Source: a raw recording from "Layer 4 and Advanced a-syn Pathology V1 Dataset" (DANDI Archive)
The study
The authors injected alpha-synuclein preformed fibrils, which seed Lewy-like aggregates, into mouse primary visual cortex (V1) and imaged neuronal calcium there in vivo, in layer 4 (3-6 months after injection) and, in other mice, at an advanced stage of pathology.

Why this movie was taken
It is one of many runs following V1 activity, not chosen for its content and possibly uneventful. Live Scnn1a-Cre:GCaMP8s mouse 1087, 6 months after injection; the file does not say whether it received fibrils or was a control. Two-photon imaging of GCaMP8s, targeted mainly to layer 4 excitatory neurons; it brightens when they fire and does not label aggregates. The run is labelled DG, read as drifting gratings; stimulus times are not stored. Left: fluorescence, fixed contrast. Right: same field, dF/F above each pixel's 30th percentile in this clip, 0% (black) to +73% (white); fine speckle is noise and embossed edges are tissue motion. Raw rate 10 Hz, 4 frames averaged, so 0.4 s per movie frame; 150 frames, 0-59.6 s, an excerpt (raw frames 91-690 of 1500). Rigidly aligned and smoothed; bleaching uncorrected. Spatial scale unknown; view may be rotated or mirrored.

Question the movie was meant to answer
Which cells, if any, change in calcium signal during the visual stimulation run, when, and are changes shared or separate?

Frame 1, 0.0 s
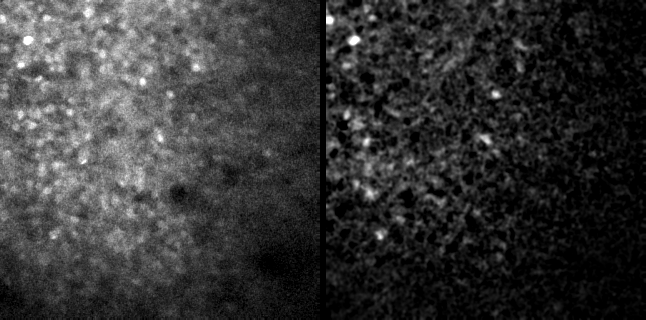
The system is a dense patch of layer 4 excitatory neurons in mouse V1, the main cortical target of visual input from the thalamus. When such a neuron spikes, voltage-gated channels let calcium in, GCaMP8s binds it and brightens, and the signal decays as pumps and buffers clear the calcium, usually over several hundred milliseconds. Drifting gratings normally recruit neurons according to their orientation and direction preference, so a healthy response should be selective. The run can show which cells fire together or alone; it cannot show aggregates, and this mouse's fibril status is unknown.

The field opens with sparse activity. Many small somata are packed into the well-labelled half, yet only about a dozen stand clearly above their own low-activity level. One soma is strongly elevated, with weaker ones scattered among quiet neighbours, so calcium is raised in separate cells rather than across the whole population. A single frame cannot say whether these cells are starting, sustaining or ending a response, or whether a grating is on. The hazy glow between somata is probably neuropil and out-of-focus cells. The dim half holds few resolvable neurons, perhaps from weaker expression or overlying vessels, so its silence is not evidence of inactivity.

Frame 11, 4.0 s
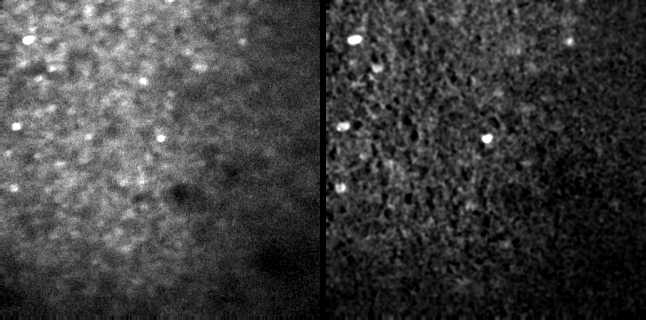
Individual layer 4 neurons change their firing on separate schedules for about three seconds, and then a tissue shift hides many of them. The strongest soma stays at the top of the display range throughout, which at GCaMP8s decay rates implies repeated spiking rather than one lingering transient. A central neuron, already clear at the opening, climbs further, while its neighbour peaks near 2 s and is well down by 4.0 s. Another cell near the well-labelled edge is up by 2 s and remains so, and a further soma below it stands out only at 3.6-4.0 s. Different tuning or spontaneous firing could each produce this staggering.

One neuron in the dim half switches on at 2.0 s, so that region does hold detectable active cells.

From 3.6 s many weakly active cells of the opening vanish in the same 0.4 s step, and by 4.0 s the image is smeared. Independently firing neurons would rarely stop together so abruptly, so movement out of focus probably explains these losses, and the latest appearance may share that cause. The diffuse glow also reaches the dim half. It was already high at 2.0-2.4 s while somata were sharp, so movement is not its only source and a neuropil contribution remains possible.

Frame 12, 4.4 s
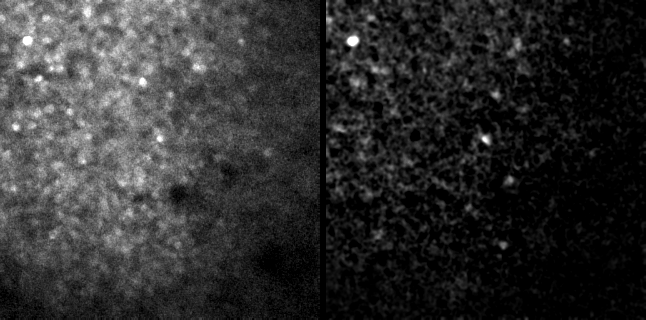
Layer 4 neurons that had dropped out begin to return as the tissue comes back into register, so their loss at 4.0 s was mostly movement rather than silence. Several somata that were undetectable at 4.0 s, including ones active in the first seconds, are raised again one 0.4 s step later. The diffuse signal falls by more than half in that step but a residual haze remains.

The strongest soma stays high, so it is probably still spiking. The central neuron looks dimmer mainly because the haze around it has gone; its rise above its surroundings is almost unchanged. The dim-half neuron has weakened, as expected if firing slowed and calcium was being cleared. Near the well-labelled edge, the upper neuron falls to about half and the lower one nearly vanishes. GCaMP8s can decay this fast, but the lower cell stood out only around the movement, so its brief appearance was probably at least partly a shift in focus.

One soma above the central neuron is bright without a clear dF/F rise, suggesting high baseline fluorescence rather than a new burst.

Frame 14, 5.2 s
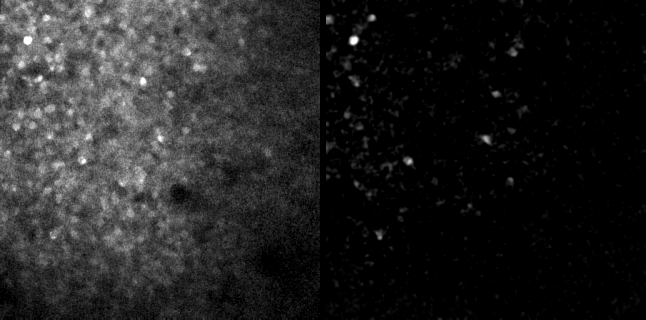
The layer 4 neurons hidden by the movement regain their signal, and a few rise beyond their earlier level as the shared background keeps falling. A soma in the middle of the well-labelled half climbs at 4.8 s and again by 5.2 s. It was already moderately active before the shift, so refocusing explains its return, while the continued climb suggests renewed spiking. A small soma beside the strongest one is up sharply by 4.8 s and stays up. It had faded to near baseline before the tissue moved, so this is better evidence for a new bout. Meanwhile the central neuron holds through 4.8 s and then dims, as expected if its firing slows. The strongest cell remains high.

These opposite changes in separate cells favour individual drive over a population-wide event, though tuning cannot be judged without stimulus times. The haze clears over about 0.8 s as somata sharpen, which fits settling tissue but also allows a decaying neuropil signal.

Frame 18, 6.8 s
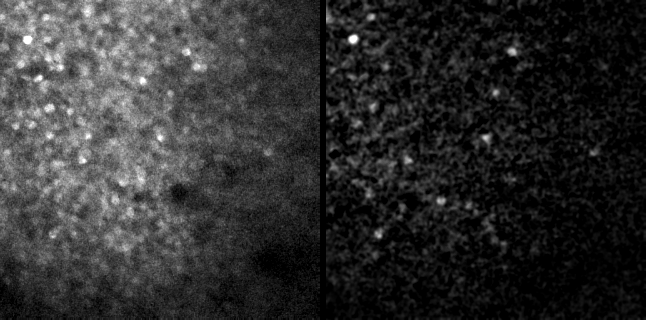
The active set of layer 4 neurons keeps turning over, with separate cells starting and weakening while others hold. The neuron in the middle of the well-labelled half strengthens through 6.4 s and then loses about a third of its signal by 6.8 s. Its firing has probably slowed, but it is still clearly raised. Below it, a soma rises from barely detectable at 5.2 s to clear at 6.8 s. A second dim-half neuron, at a different place from the one active at 2-4 s, becomes weakly visible by 6.0 s; the first stays close to its baseline. A neuron bordering the dim half brightens at 6.8 s after fluctuating at a lower level. The central and strongest cells persist, which still implies repeated spiking.

The diffuse signal rises, falls and returns between neighbouring frames and at 6.8 s reaches into the dim half, so it cannot be read as recruitment of the labelled somata. Several individual rises fall close together near 6.8 s, but three cells are too few to show shared drive.

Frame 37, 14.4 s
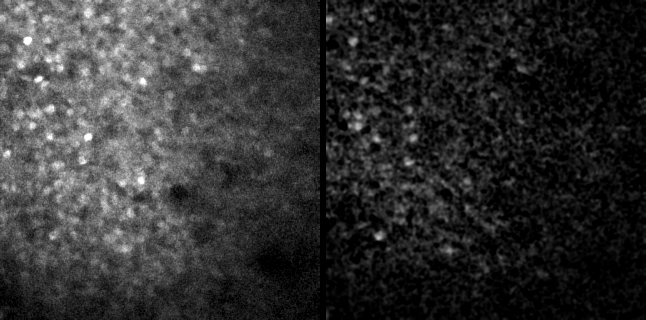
The longest-firing layer 4 neuron begins to quieten, while the active set shifts toward cells deeper in the well-labelled half. The strongest soma stays high through about 13.6 s and then loses a third or more of its dF/F by 14.4 s, as expected if sustained spiking tapers and calcium is cleared. It is weaker but not yet silent.

The neuron bordering the dim half is still active at 8.4 s but down by 8.8-9.2 s. The central neuron has dropped by 8.0 s, recovers modestly around 10-12 s and then falls again, so it fires in separate bouts. Meanwhile a soma below the strongest one is raised from 9.2 to 13.2 s, and another farther into the well-labelled half is up from 10.4 s onward. A soma toward the lower border peaks near 10.4 s, whereas its neighbour flares briefly at 8.4 s and again at 12.0 s, so proximity does not impose shared timing.

A small cluster is weakly raised together at 14.4 s, too faintly to establish shared drive. Differing tuning or spontaneous firing both remain possible.

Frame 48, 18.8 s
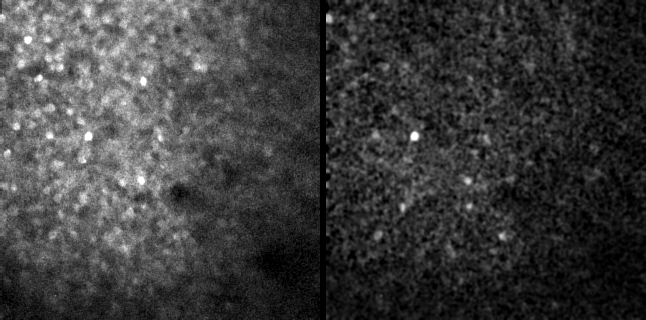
A quiet spell gives way to a burst in a few layer 4 neurons. By 16.0-16.8 s the weak cluster of 14.4 s has mostly faded and no fully imaged cell is strongly raised; one neuron cut off by the image margin remains up. Then one neuron in the well-labelled half, only slightly elevated until 16.8 s, jumps within one 0.4 s step and stays near the top of the display range to 18.8 s. That fast onset and sustained level imply a burst followed by further spiking, although the display ceiling hides any further climb.

Two other neurons join in the same second but stop sooner. One farther toward the dim half starts rising at 17.2 s, peaks near 18.0 s and is dimmer by 18.8 s; the small soma just below the bursting neuron also peaks near 18.0 s, then fades. Their clustered onsets hint at common input, possibly a preferred grating, while their different durations argue for separate responses. A few weaker cells stand out at 18.8 s, most neighbours stay quiet, and the faint frame-wide lift is too nonspecific to call a population response.

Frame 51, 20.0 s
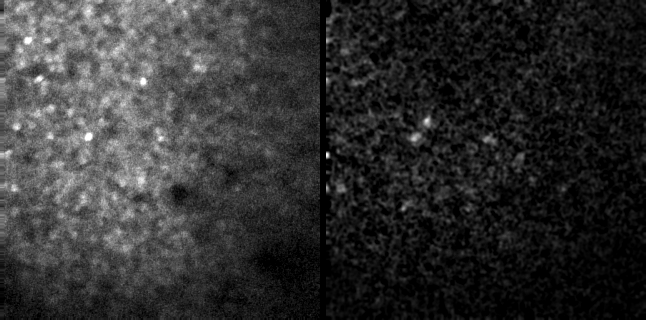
The burst is ending in the neuron that stayed high to 18.8 s, while a cell beside it takes over. Its dF/F drops in steps through 19.2 and 19.6 s and is well down by 20.0 s, which fits slowing spikes and calcium clearance over about a second. The adjacent soma is indistinct until 19.2 s, then stands out at 19.6 s and persists at 20.0 s, so these neighbours overlap only briefly. Staggered input or different tuning could explain this, but one pairing does not show that one cell drives the other.

The weaker cells raised at 18.8 s mostly fade at different times: two toward the dim half are lost or much weaker by 19.2 s, while one near the lower border lasts to about 19.6 s.

The tissue also shifts around 19.2 s and again at 20.0 s, when several resting somata dim in raw fluorescence, so a focus change probably exaggerates the final losses and the wider darkening.

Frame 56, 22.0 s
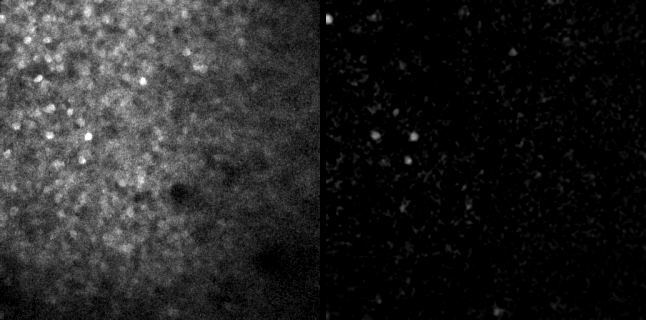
Firing passes to a new small group of layer 4 neurons, three of which then stay active together. The neuron that took over at 20.0 s peaks near 20.4 s and is almost gone by 20.8 s, a brief bout of about a second followed by calcium clearance. Its partner, in the same position as the neuron that burst at 18.8 s, is lowest near 20.4 s, then rises again by 21.2 s and holds, so it fires in a second bout after a short pause. A soma below it turns on at 20.8 s and a neighbour at 21.2 s; both persist to 22.0 s, implying continued spiking. These near-coincident onsets allow common input, perhaps a shared grating preference. The soma below had also joined this neuron's burst near 18.0 s, about four seconds earlier, so the partnership is recurring.

Toward the dim half, one neuron jumps at 20.4 s and fades over about a second; another, nearer the lower border, is briefly raised around 20.8-21.2 s. The tissue steadies as the diffuse signal drops, with a rebound at 21.2 s. Refocusing may therefore sharpen the trio, but the separate fades argue against motion alone.

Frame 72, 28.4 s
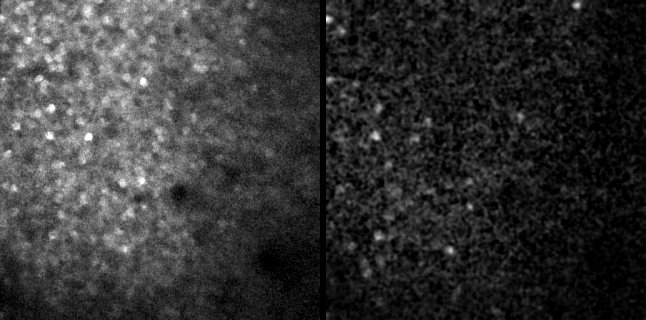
The trio of layer 4 neurons falls quiet almost together, while the neuron that had taken over at 20.0 s fires again on a regular beat. All three of the trio are dimmer at 23.2 s and nearly lost by 24.0 s, as expected when firing slows and calcium is cleared. By 26.4 s one of them is clearly active again and is still up at 28.4 s, while the 18.8 s burster recovers only weakly, so they are not locked together. The take-over neuron is briefly raised at 24.0 s and again around 28.0 s. With its bout near 20 s this makes three firings about four seconds apart, as a repeating stimulus could produce.

Other cells keep their own schedules. A neuron bordering the dim half is strong from 22.4 to 26.0 s and gone by 27.2 s. A soma beside the dark gap, probably a vessel, is up from 25.6 s and peaks near 26-27 s, and another toward the lower border peaks near 27.2 s. By 28.4 s a further cell has risen below the well-labelled cluster, and a dim-half neuron has newly appeared.

The frame-wide signal drops at 25.2 s and is high at 28.4 s without matching most individual cells, so it is not clear evidence of a population response.

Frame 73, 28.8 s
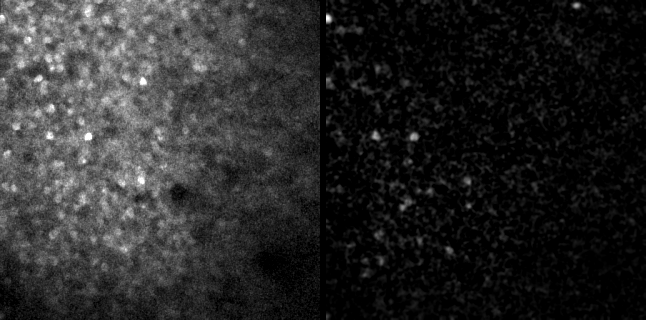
A few layer 4 neurons keep firing while the frame-wide signal collapses in one 0.4 s step, so individual activity separates from the background again. In the well-labelled half, one soma stays clearly raised, probably through continued spiking. A nearby bright soma, only weakly raised at 28.4 s, becomes about as strong despite the falling background, as expected if new spikes bring in calcium faster than it is cleared. A small adjoining pair between these cells and the lower border also emerges, too faintly to be sure of a response.

Several other cells weaken or disappear together, including the one that had risen below the cluster and one dim-half neuron, while another dim-half cell near the border remains detectable. Calcium clearance may contribute, but the tissue also sharpens and shifts slightly, so refocusing probably exaggerates both losses and gains. The shared drop therefore does not show that the population switched off together.

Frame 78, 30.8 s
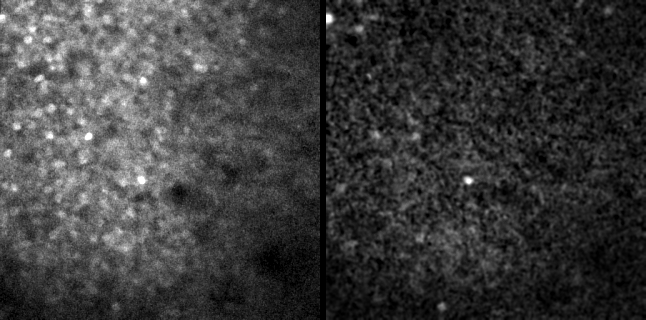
One layer 4 neuron beside the dark gap starts a strong bout of its own while the pair deeper in the well-labelled half winds down. The neuron is only weakly raised through 29.6 s, jumps within one 0.4 s step at 30.0 s and stays high to 30.8 s, which suggests a burst followed by continued spiking. The tissue is smeared at 29.2 s but sharp again by 29.6 s, before the jump, so refocusing is an unlikely cause. It is probably the cell active near 26.4 s, now firing again.

The pair holds to about 30.0 s, then weakens, as expected if spiking slows and calcium is cleared. A small soma below it peaks near 29.6 s and is lost by 30.8 s, while a cell toward the lower border fades by 30.0 s. These offset timings again favour separate drive or tuning.

The abrupt frame-wide rise at 30.8 s extends into the dim half without recruiting matching somata, so it is probably not a population response.

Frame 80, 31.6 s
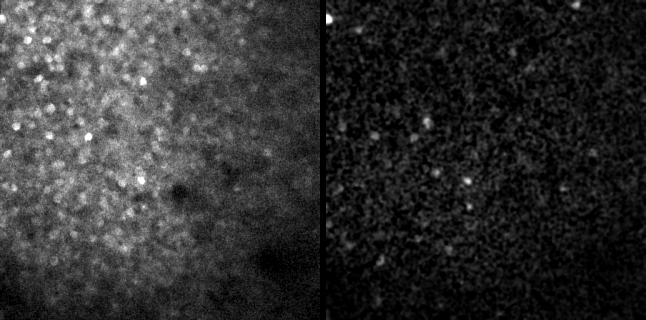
The neuron beside the dark gap begins to wind down as several other layer 4 neurons come up around it. It stays strong through 31.2 s and is dimmer but still clear by 31.6 s, as expected if its spiking slows and calcium clearance gains ground after a bout of more than a second. The largest new onset is a soma farther into the well-labelled half, which jumps from baseline at 31.6 s. It is the neuron that fired near 20, 24 and 28 s, so it keeps its spacing of about four seconds, the rhythm expected of a repeating drive rather than of random firing.

Two small somata near the gap neuron, one deeper in the well-labelled half and one just below, are barely hinted at by 31.2 s and distinct at 31.6 s, which favours new calcium entry. Two weak cells near the rhythmic neuron persist.

A few faint cells also emerge in the dim half and toward the lower border at 31.6 s. The frame-wide signal falls at that moment, which makes faint cells easier to see, so near-coincident gains among the weakest cells do not establish shared drive.

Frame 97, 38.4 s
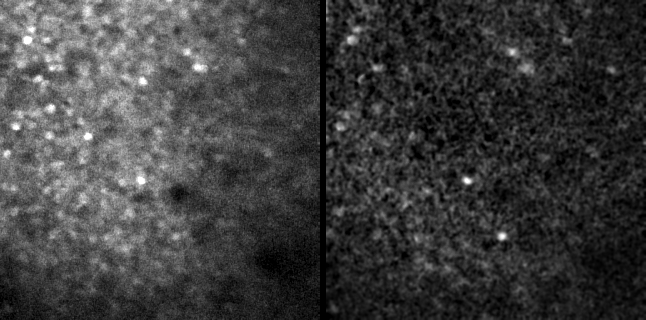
A partly overlapping group of layer 4 neurons falls quiet and then fires again about four seconds after its previous onset, which is stronger evidence for shared input than earlier single pairings. The neuron beside the dark gap, several somata deeper in the well-labelled half and a cell toward the lower border come up around 33 s. They weaken unevenly from about 35 s, are faint or lost by 36.0 s, then rise together again at 36.8-37.2 s. The image is about equally sharp in the gap and at the return, so a changing focal plane is an unlikely cause. A repeating grating could drive such a cycle. By 38.4 s the gap neuron and lower cell remain strong while the deeper ones have nearly faded in dF/F, so any common drive does not set their durations.

A neuron at the far edge of the well-labelled half stays strong to about 35 s, then declines over several seconds, probably as its firing tapers; it is cut by the image margin, so sideways movement could contribute. A neuron bordering the dim half peaks near 35.2 s and returns by 38.4 s beside a neighbour. At 38.4 s the tissue is smeared, so weak cells new in that frame need confirming.

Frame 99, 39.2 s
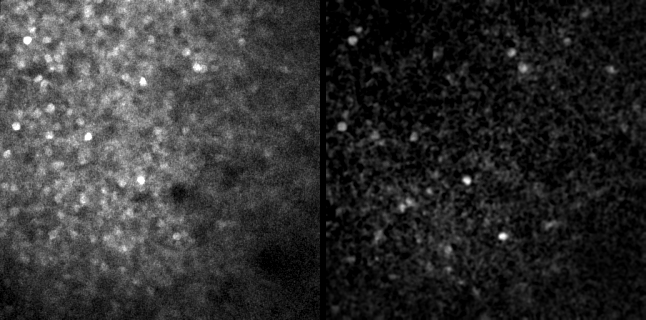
The same layer 4 neurons keep firing as the tissue settles, so the active set is holding rather than turning over. The neuron beside the dark gap and the cell toward the lower border stay strong through 39.2 s, probably through continued spiking, since their calcium shows little sign of clearance. Two cells near the far edge of the well-labelled half, the pair bordering the dim half and two weak dim-half cells also persist as the haze falls, so most of the weak cells of 38.4 s are real activity; one near the far edge is largely lost by 38.8-39.2 s and remains suspect. One of the persistent far-edge cells has the position of the long-firing soma of the opening, raised again after more than ten seconds of near silence.

A bright soma deeper in the well-labelled half rises weakly at 38.8 s and holds, perhaps with modest renewed firing. A small adjoining pair below it becomes distinct only at 39.2 s, so refocusing may contribute. Sustained overlap is compatible with shared drive, but does not show it.

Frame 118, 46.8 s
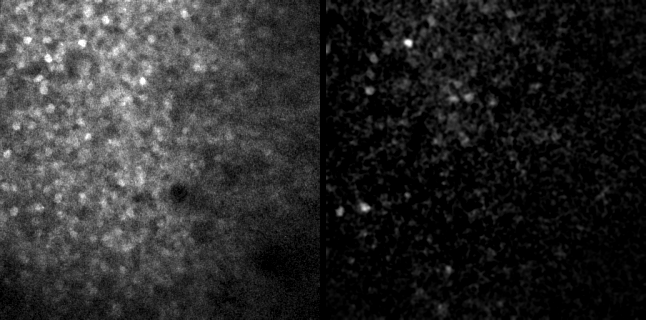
The recurring group of layer 4 neurons fires once more, and activity then passes to the far edge of the well-labelled half. The gap neuron and lower-border cell dim from 40.4 s, as expected when firing slows and calcium is cleared. At 41.6-42.0 s the deeper members come back: one, silent around 41 s, jumps to near the top of the display range within 0.4 s, two others rise beside and below it, and the lower-border cell returns. All wind down by about 44 s. The gap neuron barely recovers, so group membership is loose, but this bout comes about five seconds after the last and close to the earlier rhythm, again suggesting a common drive. The pair bordering the dim half fades by 41.6 s.

A far-edge neuron rises from 40.0 to 41.2 s, dips around 42.4-43.6 s, is strong again at 44.4-45.6 s and then declines, suggesting repeated bouts. Its neighbour comes up at about 45.6 s and outlasts it. Another soma higher in that half climbs from 44.8 s and is strong at 45.6 and 46.8 s.

At about 45-47 s, a haze around several weak somata is confined to the middle of the well-labelled half, unlike earlier frame-wide lifts. The image is sharp at 45.6 s, so local neuropil or out-of-focus cells are probably active together there.

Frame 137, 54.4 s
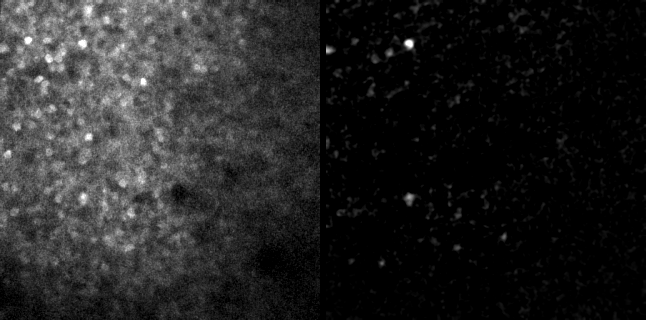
One upper soma in the well-labelled half fires in separate bouts, while other layer 4 neurons fire at intervals of about four seconds. The upper soma stays raised through 49.2 s, weakens to a low near 51-52 s, then recovers from 52.4 s and is strong by 53.6-54.4 s, so renewed spiking probably outpaced calcium clearance. The far-edge pair dims unevenly and is largely lost by 52.0 s.

The neuron that fired near 20, 24, 28 and 32 s is raised at about 48 s and strongly at 52.4 s. A neuron near the lower border also rises at 48.0 and 52.0 s, having done so near 40 and 44 s. Two separate cells on the same beat point to a common, repeating drive, possibly the gratings.

Lower in the well-labelled half, a soma is faint at 52.0 s, strong at 53.2 s and still clear at 54.4 s, suggesting sustained firing. The lower-border member of the recurring group also peaks near 53 s but is nearly gone by 54.0 s, so durations again differ.

The haze of 45-47 s is gone as a local patch at 48.0 s, with a weak remnant at 48.8 s. The lifts at 48.0 and 50.4 s span the frame, dim half included, so they do not single out labelled somata.

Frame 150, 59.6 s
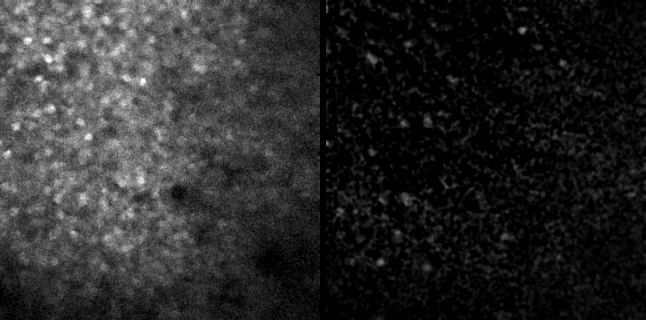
Two neighbours in the well-labelled half end their bouts almost together, and the layer 4 population finishes the clip with sparse, weak activity. The upper soma stays strongly raised through 57.2 s, so it was probably spiking for about four seconds. It falls sharply by 58.0 s and is weak at 59.6 s. Since it stays weak when the frame-wide signal recovers at 58.8 s, calcium clearance after firing slows explains its loss better than the background drop. The lower soma dips around 55.6-56.0 s, peaks again at 57.2 s and then drops over the same 0.8 s, which allows a common end of drive.

Meanwhile, a neuron near the dim half rises at 56.8 s, is strongest at 57.2-57.6 s, holds through the darkened frame at 58.0 s and then declines. Two somata beside the upper cell also rise by 56.8 s, and one lingers weakly to the end. These near-coincident onsets allow common input, but their fading differs.

The rhythmic neuron and the one near the lower border are raised again near 56 s and once more, weakly, at 59.6 s. Across the clip most bouts are cell-specific, yet a few cells recur about every four seconds, which spontaneous firing alone would not readily give; without stimulus times the link to gratings stays a guess.

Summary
Layer 4 excitatory neurons receive visual input from the thalamus. When they spike, calcium enters and GCaMP8s brightens; when firing slows, clearance dims it. Here a small, changing set of neurons fired in separate bouts while most neighbours stayed near their own baseline. The strongest early soma stayed high from 0 to about 13.6 s, implying repeated spiking, while others were active for only a second or two. Many weak cells vanished together at 3.6-4.0 s and then returned, which was probably movement rather than silence. After a quiet spell at 16.0-16.8 s, a loose group of somata deep in the well-labelled half, with a lower-border cell and a neuron beside a dark gap, fired in changing combinations near 17-18, 21-22, 29-30, 33-34, 37-38, 42-43 and 51-53 s. A different neuron fired near 20, 24, 28, 32, 40, 48, 52 and 56 s. Far-edge neurons were active at 40-48 s and an upper soma from 45 to 49 s and from 53 to 57 s. By 59.6 s only weak cells remained; mean fluorescence had fallen only about 5%, so bleaching is a minor factor.

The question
The movie answers this partly. Individual neurons clearly change, and when: compare 0.0, 20.0, 30.4, 42.4 and 56.0 s, where different sets stand out. Most changes are separate, because neighbours start and stop at different times. A minority are shared: the loose group rises together repeatedly, and a few cells recur about every 4 s. Their peaks fall mainly in two sets about half a cycle apart. The 4 s recurrence also appears in another grating run of this mouse but not in its spontaneous run, so it probably follows the stimulus, perhaps with some cells favouring one half of each grating cycle. Without stimulus times, this is an inference, and responses to particular directions cannot be identified. Frame-wide lifts change bright and dim regions by about the same fraction, so they do not identify firing of the labelled somata, though GCaMP8 indicators give strong neuropil signals [PMC10060165] and a neuropil share cannot be excluded. Nothing can be attributed to fibrils.

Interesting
1. One neuron fires on a 4 s beat through most of the clip, skipping near 36 and 44 s, and a second, near the lower border, keeps the same beat from 40 s. If a new direction is shown each cycle, cells that respond in most cycles would be weakly selective. The rhythm is fairly sure, its reading is not; test by aligning traces to stimulus times across the full run and comparing with blank periods.

2. Bouts range from about a second to more than 13 s. The longest outlasts several 4 s cycles, so it could reflect behavioural state or raised excitability rather than one grating. The difference is fairly certain, its cause is not; test with locomotion and pupil records, blank periods, and fibril versus control mice.

3. One soma in the well-labelled half is bright in raw fluorescence throughout the clip without a clear dF/F rise. It may express more indicator, hold high resting calcium or fire steadily, which a percentile baseline would hide. The pattern is fairly sure, its meaning is not; test with a calcium-insensitive co-label, lifetime imaging or targeted recording.

